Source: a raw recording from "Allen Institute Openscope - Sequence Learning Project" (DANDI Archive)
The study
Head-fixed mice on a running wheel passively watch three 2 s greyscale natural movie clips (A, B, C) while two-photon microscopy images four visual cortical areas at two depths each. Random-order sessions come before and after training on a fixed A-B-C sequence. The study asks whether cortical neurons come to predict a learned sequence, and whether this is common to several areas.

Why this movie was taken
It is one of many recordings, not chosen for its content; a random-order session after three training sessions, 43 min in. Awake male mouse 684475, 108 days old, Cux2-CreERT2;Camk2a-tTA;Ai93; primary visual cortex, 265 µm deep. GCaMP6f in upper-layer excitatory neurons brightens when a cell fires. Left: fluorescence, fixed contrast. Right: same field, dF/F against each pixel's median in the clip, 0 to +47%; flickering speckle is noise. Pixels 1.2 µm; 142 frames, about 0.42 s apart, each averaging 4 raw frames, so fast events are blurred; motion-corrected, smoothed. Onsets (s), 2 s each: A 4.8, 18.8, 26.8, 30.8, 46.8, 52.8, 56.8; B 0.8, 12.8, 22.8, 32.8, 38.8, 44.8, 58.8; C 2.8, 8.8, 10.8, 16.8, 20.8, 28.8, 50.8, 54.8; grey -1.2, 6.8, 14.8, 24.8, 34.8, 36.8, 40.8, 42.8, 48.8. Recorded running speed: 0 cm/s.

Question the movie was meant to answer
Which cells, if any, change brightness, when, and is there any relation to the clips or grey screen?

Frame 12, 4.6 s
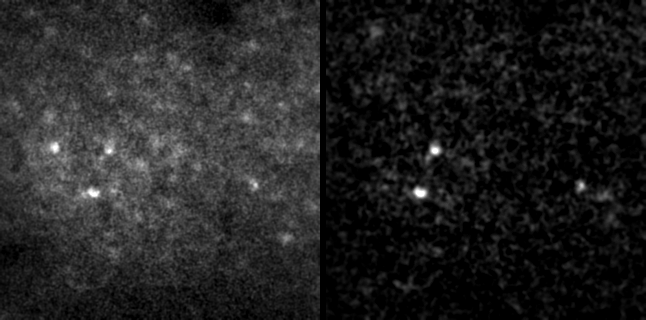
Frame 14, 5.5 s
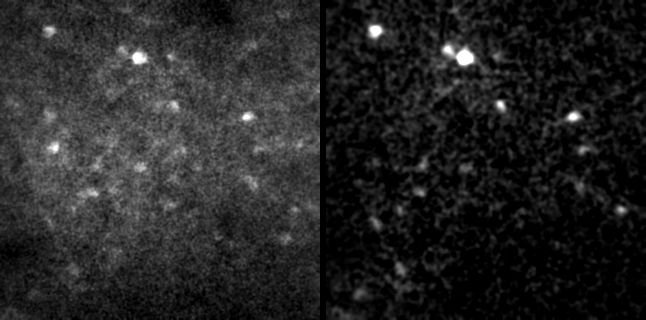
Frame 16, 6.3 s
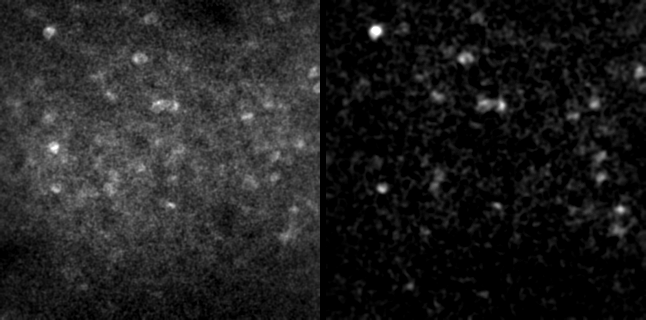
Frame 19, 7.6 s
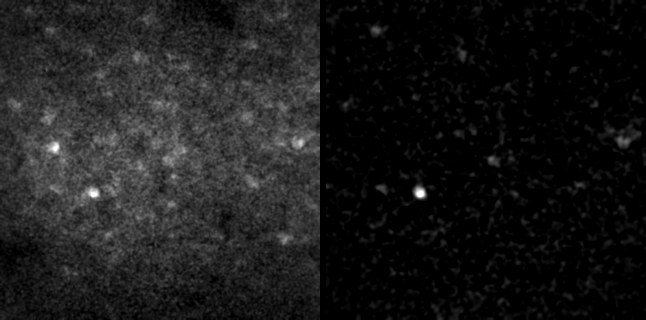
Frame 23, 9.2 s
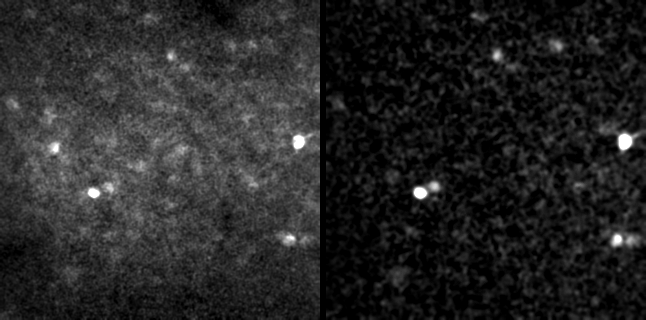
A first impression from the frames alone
One neuron fires both late in B and at the start of C, on either side of the trained B-to-C boundary. The same soma is raised around C's onset (3.4, 9.2 and 21.0 s) and is intense about 1.5 s into B at 14.3 and 24.4 s, although grey follows both of those Bs. In the trained A-B-C order, late B leads straight into C. A C-onset cell that has moved part of its firing into late B is what sequence learning could produce; this is inference. Alternatives are that the end of B shares visual features with the start of C, or that the cell responds loosely to many things, since it also rises early in some As (27.3 s). It fired in only two of six Bs.

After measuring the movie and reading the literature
One visual neuron fires at several clip moments
One visual cortex neuron fired at the start of clip C (5 of 6 early showings) and late in clip B (2 of 3), but it also rose, more weakly, at the start of clip A and then fell silent for half a minute, so this one-minute excerpt gives no evidence that it learned to expect C after B.

The tests that would decide whether learning moved this cell's firing could not be run: its average over whole sessions before and after training, and a comparison of the clip images in its receptive field. What follows concerns one cell in one minute.

The reader's description holds. One compact soma brightens just after C starts in 5 of 6 early showings and more strongly about 1.5 s into 2 of 3 early Bs, both followed by grey. The bright patch is the same in both (r 0.99), and the neighbour is silent during the largest event. Processing did not create it: sideways shift is negligible, no frames repeat, and the events appear in the fluorescence as well as in dF/F. Averaging four raw frames blurs timing to about 0.4 s, saturation clips the largest event, and a 59 s excerpt cannot give reliable trial averages.

Two further facts weaken the B-to-C story. The cell also rises after A starts: 4 of 4 early As at a lenient threshold, 2 of 4 at a stricter one, with a borderline shift test (p 0.051). A does not follow B in the trained order. And after 32.5 s the cell is silent through five A or C onsets and three late Bs. Others changed too: 7 of 11 early-active cells stopped, about twice the chance number. Gain, arousal or gaze could do this. The soma's baseline also falls, so a slight focus change remains possible.

Several brief, movie-timed responses in one neuron are what V1 is already known to show, as is unstable strength of each. Across 103 ROIs, one combined late B with C onset, against 0.58 expected if the two were unrelated. Late B raised average activity over early B in 5 of 6 movies, including an untrained mouse, but significantly in only 2, with the reverse in 1; in this movie late B was no higher than the overall level.

Some measurements do not help my reading. No cell in the untrained mouse combined the two responses once carry-over was removed. The late-B part rests on two events and a window chosen after seeing them (p 0.013-0.02), so it may be unrelated to the clip. The same soma six days earlier, after 500 A-B-C repeats, showed late B in 0 of 6, but hardly answered C, so this is weak evidence against learning. The next-day plane misses the cell.

Seen: one soma, late-B and C-onset events, weaker A-onset events, later silence. Untested: visual feature, state, learning. The best account is ordinary multi-peaked tuning with changing responsiveness.

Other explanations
(1) C-onset firing moved into late B by learning: about 5%. For: timing, trained mouse, late B larger than C onset. Against: A onset also drives the cell; late B in 2 of 6; matched cell 0 of 6 after 500 A-B-C repeats, weak because it barely answered C. Population late-B against early-C correlation is -0.26 here; others 0.06, -0.32, 0.03, -0.47, -0.36. Mean-centring biases these negative and they do not test one cell.
(2) Late B, early C and perhaps early A share a feature in the receptive field: part of the favoured explanation; untested.
(3) Late-B events unrelated to the clip (spontaneous or state-driven): about 20%. Two events, post hoc p 0.013-0.02, and the neighbour fires in the first.
(4) Neighbour contamination: excluded by footprint and by 24.4 s.
(5) Silence from focus drift: unlikely, not excluded. Sideways shift is nil; similarity to both other planes barely changes (0.789-0.804 and 0.886-0.899), but the soma's baseline contrast falls from 121-145 to 95-100 raw units, as lower firing or a small depth change would both give. 7 of 11 early-active cells went silent and 3 did the reverse; 3.4 expected by shifts, p 0.028, favouring a state, gaze or plane change.

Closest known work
Nearest: PMC8397750 (opened, passages): single V1 cells answer repeated natural movies with several brief, precisely timed episodes whose gain varies separately across weeks. Same: several timed responses in one cell, unstable strength. Differs: no sequence training; change over weeks, here within a minute.
PMC10619982 (opened, passages): V1 mean 10.4 movie-fields per cell; tuning intact in immobile mice. Differs: electrophysiology, another movie, no A-B-C training.
PMC10849505 (opened, passages): V1 L2/3, ABCD training; after it more cells active at onset or just before the next element. Nearest to the learning idea. Differs: before/after comparison.
PMC9894584, PMC8169103 (abstracts only): human fMRI anticipation.
Left as new: only this particular cell's clip moments, which is not a new phenomenon.

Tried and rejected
Changed after rechecking: 'A onset equally reliable' withdrawn, since it holds at z 3 (4 of 4) but not z 4 (2 of 4). 'Late B is a generally effective moment' narrowed to a rise over early B in 5 of 6 movies, significant in 2 and reversed in 1. Focus drift downgraded from near-excluded to unlikely.
Earlier: three late-B plus C-onset cells in the untrained mouse dropped to 0 when C after B was excluded for calcium carry-over. First registration failed on a library argument, redone. Late-B population correlations range from -0.44 to 0.31 with early A and are biased by centring; not relied on. Late B 2 of 3 against 0 of 3 is uninformative, p 0.4.

